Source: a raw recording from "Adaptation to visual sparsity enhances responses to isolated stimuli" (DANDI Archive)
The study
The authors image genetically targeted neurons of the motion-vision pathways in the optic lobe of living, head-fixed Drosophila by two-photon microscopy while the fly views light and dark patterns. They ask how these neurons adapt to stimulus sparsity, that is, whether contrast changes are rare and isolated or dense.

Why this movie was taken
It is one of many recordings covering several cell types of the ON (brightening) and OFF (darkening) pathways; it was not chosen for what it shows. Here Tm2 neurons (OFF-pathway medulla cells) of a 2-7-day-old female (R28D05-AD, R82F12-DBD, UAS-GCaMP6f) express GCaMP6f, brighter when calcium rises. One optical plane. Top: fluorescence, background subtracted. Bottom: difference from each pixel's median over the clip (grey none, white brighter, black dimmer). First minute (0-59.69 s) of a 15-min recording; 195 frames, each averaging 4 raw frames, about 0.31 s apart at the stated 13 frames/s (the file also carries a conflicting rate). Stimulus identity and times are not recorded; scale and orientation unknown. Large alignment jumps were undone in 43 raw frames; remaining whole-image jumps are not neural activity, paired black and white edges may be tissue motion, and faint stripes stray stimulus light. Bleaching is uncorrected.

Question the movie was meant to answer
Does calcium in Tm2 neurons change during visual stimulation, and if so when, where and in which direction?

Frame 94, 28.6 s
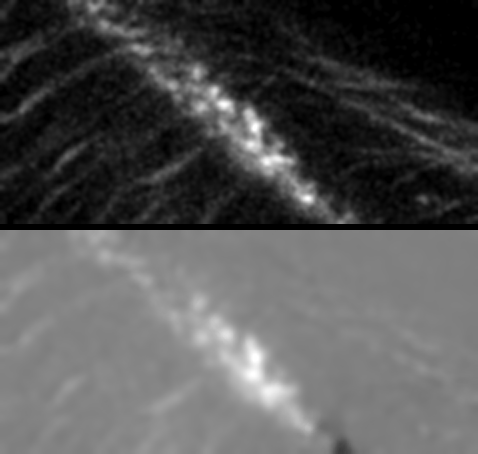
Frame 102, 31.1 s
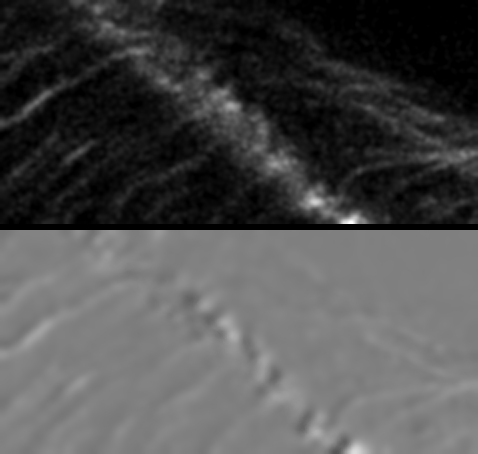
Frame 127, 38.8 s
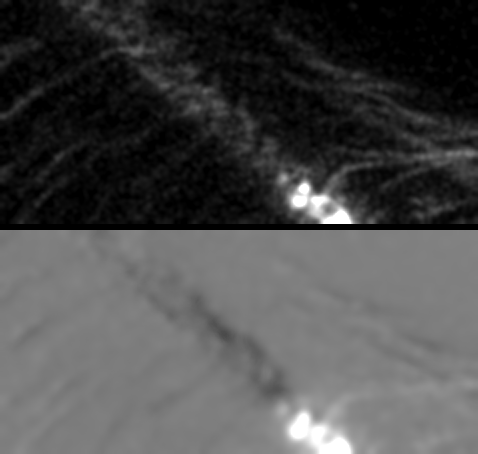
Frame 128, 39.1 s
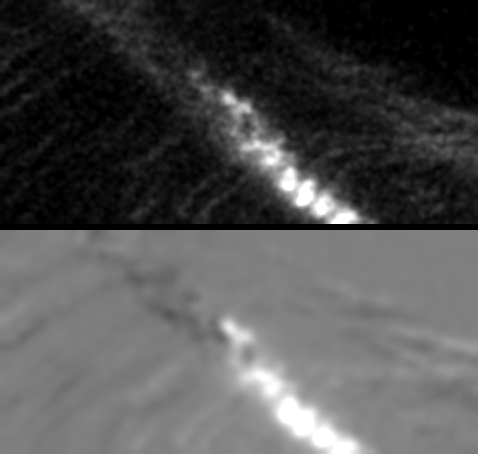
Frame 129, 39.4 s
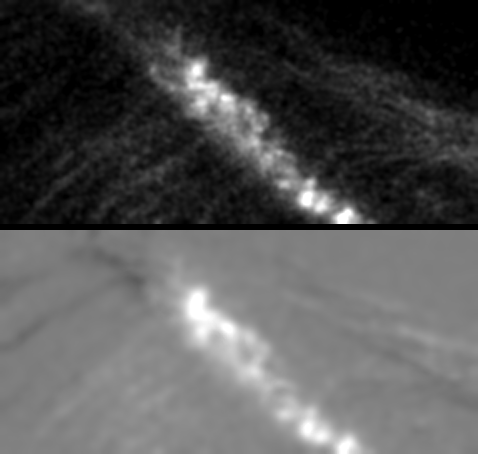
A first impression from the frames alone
Four calcium sweeps cross the columns in both directions at about the same speed. Seen: recognisable arbours brighten in turn to two to three times their clip median. The order is far end to converging-fibre end at 28.0-28.9 s and 56.3-57.2 s, and the reverse at 38.8-39.7 s and 47.1-48.0 s. Each crossing takes about 0.9-1 s, at intervals of roughly 8-11 s. Known: medulla columns are retinotopic and Tm2 gets major L2 input. Inference: bars or edges moving both ways drive each column in turn. A fixed tissue wave or one stereotyped plane shift would not readily give both orders at equal speed. Polarity is unproven, since a bar has both a dark and a bright edge.

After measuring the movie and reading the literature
Activity sweeps both ways across fly visual map
In one fly, calcium in a row of Tm2 visual nerve cells brightened in strict sequence four times, twice in each direction, most likely because edges or bars were moving across the screen, although the stimulus record needed to prove this is missing.

The tests that would settle the cause cannot be run: there is no stimulus log, red reference channel, stimulus-off control or raw frame series. What follows shows an order of brightening in one Tm2 fly and infers its cause.

Tm2 cells repeat in columns, each serving a neighbouring point of the visual field, so an edge crossing the screen should cross the arbour layer too. In this movie 4 of 4 claimed events do so: far end first at 28.3 and 56.6 s, the reverse at 39.1 and 47.3 s. Onset is nearly linear in position (R2 0.97-0.99), crossings take 0.94-1.10 s, and peaks reach 2.3-2.5 times the clip median. The remaining 7 of 11 detected brightenings are unordered, as are all 111 null windows at R2 0.9.

Some measurements go against the reading. Both reverse sweeps overlap a shift or loss of focus: the local pattern match falls as low as 0.31 at frames 128-129 and 154-155. Undisturbed frames on either side of the disturbance still show the reverse order, but details of those two sweeps should not be trusted. The fibre end also brightens once, unexplained, just before the last sweep. Each displayed frame averages four raw frames, so a crossing spans only 3-4 samples. Averaging blurs the front but would not create a reversible order, and the result does not depend on registration.

Other movies help. In a Tm3 fly 2 of 9 events are sweeps of about a second in opposite orders, with a stable image in all 13 frames tested. In three further flies (two Tm2, one Mi1) 24 of 24 selected sharp events have the sign expected of an alternating schedule, 21 of 24 with an interval excluding zero, and event times agree to about 0.4 s. That selection was made after seeing the traces, and those crossings are too fast to resolve speed. The T4/T5 movie shows no sweep. The main movie does not follow the others' alternating schedule.

A moving edge or bar is the best explanation (about 95%); whether dark or light is untested. The claim covers this Tm2 recording, with clear support from one Tm3 fly, not all medulla cells.

The nearest paper that I opened reports the same kind of consecutive, direction-reversing activation in the blowfly medulla (PMC3466426). Identified Drosophila cells are all that this adds, and the outcome is expected. The source paper itself could not be found. A dip moving ahead of the front appears in 3 of 4 sweeps, only one of them clean, and is not claimed. The observation is real and ordinary.

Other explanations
1. Tissue motion or focal-plane change as the whole cause (about 3%). For: disturbance at frames 128-129 and 154-155, in 2 of 4 sweeps. Against: the far-end-first pair keep a match of 0.69-0.92; undisturbed frames before and after the disturbance hold the reverse order; Tm3 sweeps both ways with match 0.85-0.94. It probably distorts details of sweeps 2 and 3.
2. Spontaneous travelling wave (about 1%). For: one movie without a log cannot exclude it. Against: both directions, shared timing across three other flies.
3. Scan, averaging, registration or display artefact (under 1%). Unregistered crossings are 0.92-1.11 s; saturation 0.035%; a front lasting 3-4 averaged frames in both directions is not a within-frame scan delay.
4. Within the main explanation, dark edge, light edge or bar cannot be told apart. The record says sparse stimuli of either polarity excite both pathways, so the OFF label does not decide it.

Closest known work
PMC3466426 (opened, passages read): nearest. Blowfly medulla loaded with calcium dye; bright and dark moving edges raise calcium in all four directions, and edges moving vertically activate tangential structures consecutively, tilted oppositely for up and down (text on Figure 7A). Same: ordered, reversible retinotopic activation in the medulla. Differs: Calliphora, mixed unidentified cells. All that is left here is the same thing displayed in genetically identified Drosophila Tm2 (and Tm3), an expected extension.
PMC8371135 (opened, passages read): Drosophila OFF-pathway interneurons including Tm2 imaged; Tm9 receptive fields mapped with bars. No sweep map in the passages read.
PMC13211874 (opened, passages read): C2 and C3 respond to moving ON edges without direction preference; other cells.
PMC5737883 and PMC10673857 (opened, passages read): context only.
Reiff et al. 2010, 'Visualizing retinotopic half-wave rectified input', seen only in a reference list, not opened: a lead.

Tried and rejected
- Library sub-pixel registration failed; integer cross-correlation replaced it. It jumps 16 px at frame 128, so crossings were repeated without it.
- First null used windows overlapping sweep 1; replaced by 111 non-overlapping windows.
- Earlier statement that spots stay recognisable in all sweeps: measured and withdrawn for frames 128-129 and 154-155.
- Moving dip ahead of the front: 3 of 4, one clean; not claimed.
- Longer tail after far-end-first sweeps (1.4-1.6 against 1.1-1.3): two sweeps per direction, stimulus unknown.
- Polarity from Tm2 against Mi1 timing: receptive-field position would give the same offsets.
- T4/T5 plane fit: no sweep.

